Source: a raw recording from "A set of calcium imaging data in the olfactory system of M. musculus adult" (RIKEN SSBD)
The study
Two-photon GCaMP imaging in living adult mice of olfactory sensory neurons and of mitral/tufted cell dendrites in olfactory bulb glomeruli, under controlled nasal airflow and odor. Series vary airflow rate, odor, dilution, and periodic versus continuous airflow.

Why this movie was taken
It is one trial of many, not chosen for what it shows, and may be uneventful. It images mitral/tufted cells (dendrites in glomeruli, inferred); GCaMP variant not recorded. Odor is probably ethyl hexanoate 1:100 (label 'Ehx100', but dataset label 'Hex', so uncertain). Airflow is periodic, one artificial sniff per 0.6 s (inferred). Odor onset, about 54 s, is inferred from sampled trials of the series, not recorded. Both panels show the same 509 x 24 µm strip, 0.66 µm per pixel. Top: fluorescence (gray). Bottom: dF/F against the 47-52 s mean, blurred 4 µm: black no change, red +30%, yellow +80%, white +150% or more (clipped), blue -25%, cyan -50%. 207 frames, 0.106 s apart, each averaging 3 scans, cover 47.0-68.8 s of a 76 s recording. No motion or bleaching correction; detector offset not subtracted.

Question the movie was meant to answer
Does calcium signal in this strip change during odor and periodic airflow, and if so where, when and in which direction?

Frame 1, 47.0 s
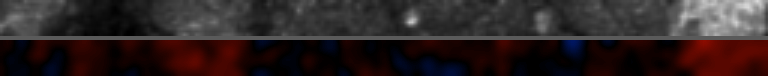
Mitral and tufted cells, the olfactory bulb's output neurons, send apical dendrites into glomeruli, where each tuft receives glutamate from sensory axons that all express the same odorant receptor. Synaptic input and dendritic spikes let calcium in, and GCaMP reports it; periglomerular and other local interneurons can hold the same tufts down, so an odor may raise calcium in some glomeruli and lower it in others. Known work also shows that some sensory neurons respond to airflow pressure itself, so artificial sniffs about every 0.6 s may pace the tufts without odor. The experiment asks how odor, probably ethyl hexanoate arriving near 54 s, adds to that rhythm.

For now the network is at its pre-odor baseline. One strongly fluorescent territory at an end of the strip, about 60 µm wide and cut off by the border, is probably a glomerular tuft with high resting calcium or dense indicator. It and a dimmer patch near the opposite end sit modestly above their own 47–52 s mean, while the tissue between is near zero. This could be one phase of a sniff-locked cycle or a slower spontaneous fluctuation; a single frame cannot decide. The compact bright spots, roughly 8 µm across, may be small cell bodies or dendrites in cross-section.

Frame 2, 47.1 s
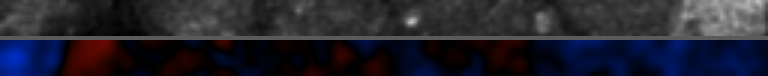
Several glomerular tufts lose calcium signal together, still before odor. In 0.1 s the strongly fluorescent tuft goes from about 11% above its mean to 6% below, the dim-end border tissue falls from its mean to about 11% below, and tissue beside the strong tuft dips by a few percent. The compact spots and the tuft's border stay in place, so a sideways shift of the bulb is an unlikely cause, although a small movement in depth is not excluded. The dark gap beside the dim end rises slightly, but it has so little resting signal that a small change in scattered light or position could do that.

Once calcium entry stops, pumps and exchangers clear it from the dendrites. Fast indicators can follow: GCaMP6f decays in about 150 ms in mouse cortical neurons [PMC7378796], though the variant here is unknown. This may therefore be the falling side of an airflow-driven transient, peaking before or at the first frame; recurrence every 0.6 s would support that.

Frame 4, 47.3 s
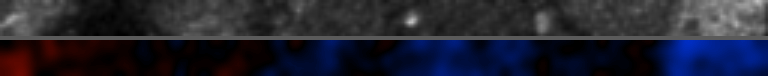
The strongly fluorescent glomerular tuft is probably clearing calcium after a small pre-odor transient. Its signal keeps falling at first, reaching roughly 20% below its mean, then begins to recover, to about 12% below. The drop fills the territory up to its border, as expected if tufts sharing one sensory input quiet together, while the border and the compact bright spots hold position. With the 47.0 s elevation, the decline spans about 0.2 s, plausible for a fast indicator between artificial sniffs. A shift in depth could still dim the tuft without moving its border.

At the opposite end, the border tissue turns first, going from about 12% below its mean to 6% above as a bright process there becomes clearer. The whole tissue brightens with that process, so a tuft entering its next airflow-driven rise slightly earlier than the strong tuft fits better than one process drifting into focus. One partial cycle cannot establish pacing.

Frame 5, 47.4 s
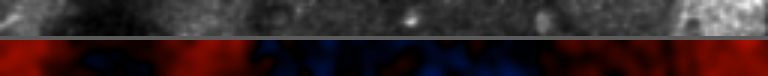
Calcium is probably rising again in several glomerular tufts at once, still well before odor. Within 0.1 s the strongly fluorescent tuft goes from about 12% below its mean to 15% above it. A broad dim patch near the opposite end, roughly 60 µm wide, rises from near baseline to about 11% above. The border tissue beside it, already slightly elevated a frame ago, climbs further to about 15% above, while the dark gap and most of the middle remain near or slightly below their mean.

This step is steeper than either step of the preceding fall, which suits synaptic calcium entry followed by slower clearance. Shared airflow could drive separate glomeruli together, through pressure-sensitive sensory neurons or residual odorants. The compact spots hold position and the strong tuft brightens with its texture unchanged, arguing against movement, although a small depth shift cannot be ruled out. One fall and rise is compatible with 0.6 s sniffs but does not establish that period.

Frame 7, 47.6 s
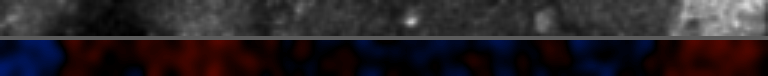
The strong glomerular tuft appears to be passing the peak of a small calcium transient and starting to clear it, still before odor. Its signal climbs a little further, to just under 20% above its mean, then drops to about 6% above. The dim patch near the opposite end holds its elevation and then subsides with it, while the middle stays near baseline. The strong tuft was at a similar modest elevation, about to fall, 0.6 s ago. That is the first recurrence at the presumed sniff interval and modestly favors airflow pacing, though one repeat is thin evidence.

The border tissue at the dim end is ahead in the same cycle: it has already turned, falling from about 15% above its mean to 8% above and then 6% below as the strong tuft peaks. The step is no steeper than the strong tuft's own fall, so clearance on an earlier phase can explain it, and its bright process simply dims with the rest of the tissue. The tufts may therefore receive their airflow-driven input, or local inhibition, at slightly different times.

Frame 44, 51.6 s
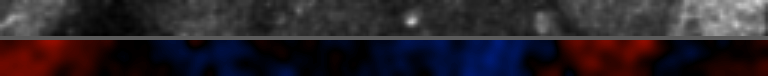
The tufts stay in a pre-odor rhythm through these four seconds, rising and falling about every 0.6 s with the same layout. The strong tuft repeatedly climbs from about 20% below its mean to nearly 20% above within 0.2–0.3 s, then sinks back over 0.3–0.4 s; the dim-end border tissue swings about 15% either way and the rounded territory beside the strong tuft about 8–10%. Entry faster than clearance, repeated every cycle with no matching sideways displacement of the tissue, makes sniff pacing much likelier than breathing-linked motion. Only the broad dim patch slips, its cycle mean falling from about 5% above to 3% below; a change that slow suggests bleaching or slight focus drift.

The glomeruli are not in step. The dim-end border tissue and the rounded territory peak some 0.05–0.07 s before the strong tuft, and the middle tissue, which moves only a few percent, peaks about 0.1 s after it. Such staggering could reflect different airflow sensitivity, local inhibition or a different mix of cells; in anesthetized mice mitral and tufted cells lock to different phases of the sniff [PMC7378796].

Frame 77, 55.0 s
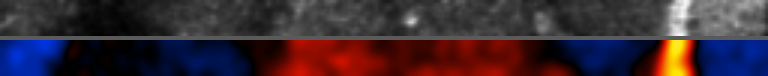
After three more seconds of unchanged sniff-paced cycling, odor has probably just reached the bulb, about a second after the inferred onset: a narrow compartment along the edge of the strong tuft fills with calcium in about 0.1 s. This band, roughly 15 µm wide and crossing the whole strip, goes from near its mean to about 70–80% above. The tuft beside it stays some 12% below, and landmarks hold position, so movement is unlikely. Until now the band cycled in step with the strong tuft; it now looks like a separate element, perhaps a thick apical dendrite or a sliver of another glomerulus. So fast a rise suits strong synaptic drive or dendritic spiking.

The middle tissue, about 160 µm across, climbs to roughly 15–20% above its mean in the same frame, after having started to subside, so this may be a second, odor-linked input just beginning. The other tufts are at a low phase within their usual cyclic range, with no clear odor inhibition. Persistence over coming sniffs would separate odor from a spontaneous burst.

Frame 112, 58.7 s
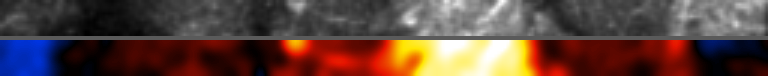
Odor has most likely switched on a large, sustained calcium response in one middle glomerulus. Its tuft, some 65 µm across at its brightest core and about 85 µm with its shoulders, near the 78 µm median for mouse glomeruli [PMC12686850], leaps within about 0.2 s of 55.0 s from 15% above baseline past the map's 150% ceiling. At every sniff since it has exceeded that ceiling and fallen back only to roughly 90–100% above, so input returns before pumps and exchangers clear the last load. The neighboring middle unit responds independently: it surges to nearly 90% on the first sniff, sinks to baseline by 56.2 s while the responder is still about 95% up, then cycles between about 10% and 45–50% above. Scattered light therefore contributes little to it.

The edge band peaks about 110% above its mean and adapts over several sniffs to about 5–40%. The strong tuft is lifted by about 15% at first and is back near its usual cycle now. The dim-end tissue misses the upswing due in the very first odor sniff and stays some 15–30% below, its ripple halved. So sudden a drop argues against focus drift. Inhibition by periglomerular or short-axon cells is possible, but when mitral/tufted calcium is suppressed, glutamate input is usually suppressed too [PMC8059884], so reduced sensory input is at least as likely. The rhythm also shifts: the dim-end and rounded territories now peak about 0.13 s before the strong tuft.

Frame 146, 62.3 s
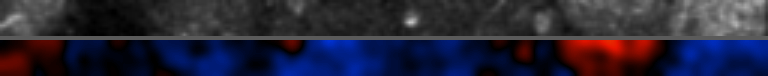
The odor response has ended, and pumps and exchangers have cleared the large calcium load from the responsive middle glomerulus. After ten sniff-paced peaks from 55.3 s, the last near 60.8 s, no further surge arrives and the tuft's signal falls smoothly, to about a third every quarter second, reaching baseline by about 61.8 s. Clearance that slow, with sniffs 0.6 s apart, leaves a residue at each new input, which largely explains the plateau. Odor offset is the likeliest cause, though its timing is not recorded; receptor adaptation or inhibition could also end the input. A compact spot, probably a cell body, stands out again near its baseline brightness.

Sniff pacing continues without that drive. The dim-end tissue regains its upswings sniff by sniff, now running from about 24% below its mean to 6% above, so its depression is reversing with the odor response; this favors inhibition or altered sensory input over slow focus drift. The rounded territory swings from near baseline to about 15–18% above. The strong tuft now cycles from near its mean to about 30% below, and the unit beside the responder stays about 10% low. Such undershoot could reflect lingering inhibition or reduced sensory input, but bleaching may contribute.

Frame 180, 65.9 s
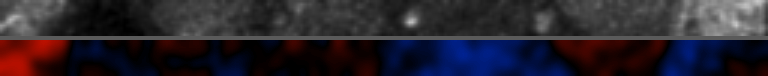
The bulb has largely gone back to its sniff-paced, pre-odor state, with no large odor response left. The glomeruli peak in their old order: the dim-end border tissue rises first, swinging from about 15% below its mean to 16–18% above, the strong tuft follows about 0.08 s later, and a middle territory some 75 µm wide comes last, reaching only about 8% above. During the odor the dim-end lead had lengthened to about 0.13 s, so odor shifted the timing only for as long as it lasted. The restored lag suggests it belongs to each glomerulus's own airflow-driven input or local inhibition.

The aftereffects are fading unevenly. The strong tuft again crosses its mean, from about 26% below to 12% above. This partial recovery weakens bleaching as the main cause of its earlier undershoot, and favors waning inhibition or returning airflow input. The rounded territory now swings only about 5–8% either side of its mean, so its raised cycle at 62.3 s was temporary. Tissue around the compact spot mostly stays 3–10% low; lingering inhibition, mild bleaching or slight focus drift could each explain that.

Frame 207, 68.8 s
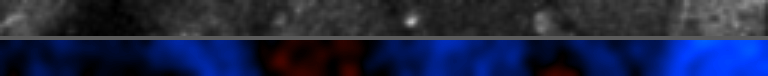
By the end of the record, the tufts are still following sniff-paced calcium cycles, with no return of the large odor response; the strong tuft's low signal at the last moment is the trough of a cycle. It climbs from about 24% below its mean to 10% above in 0.2 s, most of it in one frame, then sinks back over roughly 0.3–0.4 s, consistent with quick entry and slower clearance. The dim-end tissue again leads, the rounded territory and strong tuft follow, and a middle territory peaks last, so their staggered timing survived the odor.

Some offsets remain. That middle territory cycles from near its mean to about 10% above, about 5% up on average, perhaps from residual drive. The broad dim patch stays 2–13% below, but it had already slipped about 5% below before odor, so bleaching or slow focus drift explains its offset at least as well as reduced input or inhibition. The opposite offset of the middle territory argues against uniform bleaching alone. Overall, odor probably added a large, local, reversible response to an ongoing rhythm; without a recorded onset or repeats, that attribution stays tentative.

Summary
Mitral and tufted cell dendrites take glutamate from sensory axons in glomeruli, and local interneurons can restrain them; GCaMP reports the resulting calcium. From 47 to 55 s, several tufts rose and fell every 0.60 s, about 20% either side of the mean in the strong tuft, 15% in the dim-end tissue and 8% in the rounded territory, probably paced by the artificial sniffs. The dim-end tissue led the strong tuft by about 0.07 s, and middle tissue peaked about 0.1 s after it. Near 55.0 s a narrow band beside the strong tuft surged, then adapted over about five seconds. A middle glomerulus began about 0.1 s later, passed 150% within two frames, and made ten peaks 0.6 s apart on a raised plateau, the last near 60.8 s. Sniff-driven entry outpaced clearance, whose time constant was about 0.25 s. Its neighbor surged on the first sniff, sank to baseline by 56.2 s, then cycled moderately. The dim-end tissue dropped 15–30% from the first odor sniff, and the strong tuft kept cycling after a small early lift. The responder returned to baseline by about 61.8 s, slightly below it later, while sniff-paced cycles continued to 68.8 s.

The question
Partly. Calcium clearly changes: rhythmically in several tufts throughout (47.0–68.8 s), and strongly upward in one middle glomerulus from about 55.1 to 61 s. The edge band rises first, near 55.0 s, its neighbor unit rises up to 90%, and the dim-end tissue stays low from 55.2 s, recovering by about 63.5 s. The rise is large, abrupt, local and reversible, so odor is the likely cause, beginning about 1 s after the inferred onset. The rhythm is not explained by sideways movement: cyclic displacement of the tissue is at most about 0.2 µm, and glomeruli differ in phase. Motion in depth is not excluded. Odor and airflow times are not recorded, and there is no blank or no-airflow trial, so attribution to odor or sniff remains inferred. The smaller slow decreases, such as in the broad dim patch, which began before odor, could be bleaching or focus drift.

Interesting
First, tufts keep one order within the cycle before and after odor, but odor shifts their timing. Against the steady 0.6 s clock, the dim-end, rounded and broad dim territories peak about 0.03–0.05 s earlier and the responder's neighbor about 0.1 s earlier during the response, then return. I am fairly sure of this, less of the cause. Different mechanosensitivity, local inhibition or mitral versus tufted locking [PMC7378796] are candidates. Varying airflow rate with a recorded pressure trace, then blocking GABA receptors, would test them.

Second, the dim-end tissue loses its upswing in the very first odor sniff, keeps under half its ripple, and regains it over several sniffs from 61 s. The abrupt start argues against drift. Lateral inhibition or reduced sensory input could do it; in glutamate imaging, suppressed mitral/tufted calcium nearly always came with suppressed glutamate input [PMC8059884], so the second deserves equal weight. Repeat trials with simultaneous imaging of sensory axon terminals, and silencing of periglomerular or short-axon cells, would separate them.

Third, adaptation differs between neighbors. The responder's peaks and between-sniff troughs both decline by about a fifth over ten sniffs, while the edge band loses most of its response and the neighbor drops after one sniff. Receptor adaptation, synaptic depression or growing inhibition could do this. After 30 s of odor, glomerular habituation was traced mainly to the sensory neurons [PMC4585128], but that need not hold over six seconds. Imaging axon terminals and tufts together, across odor durations, would locate it.

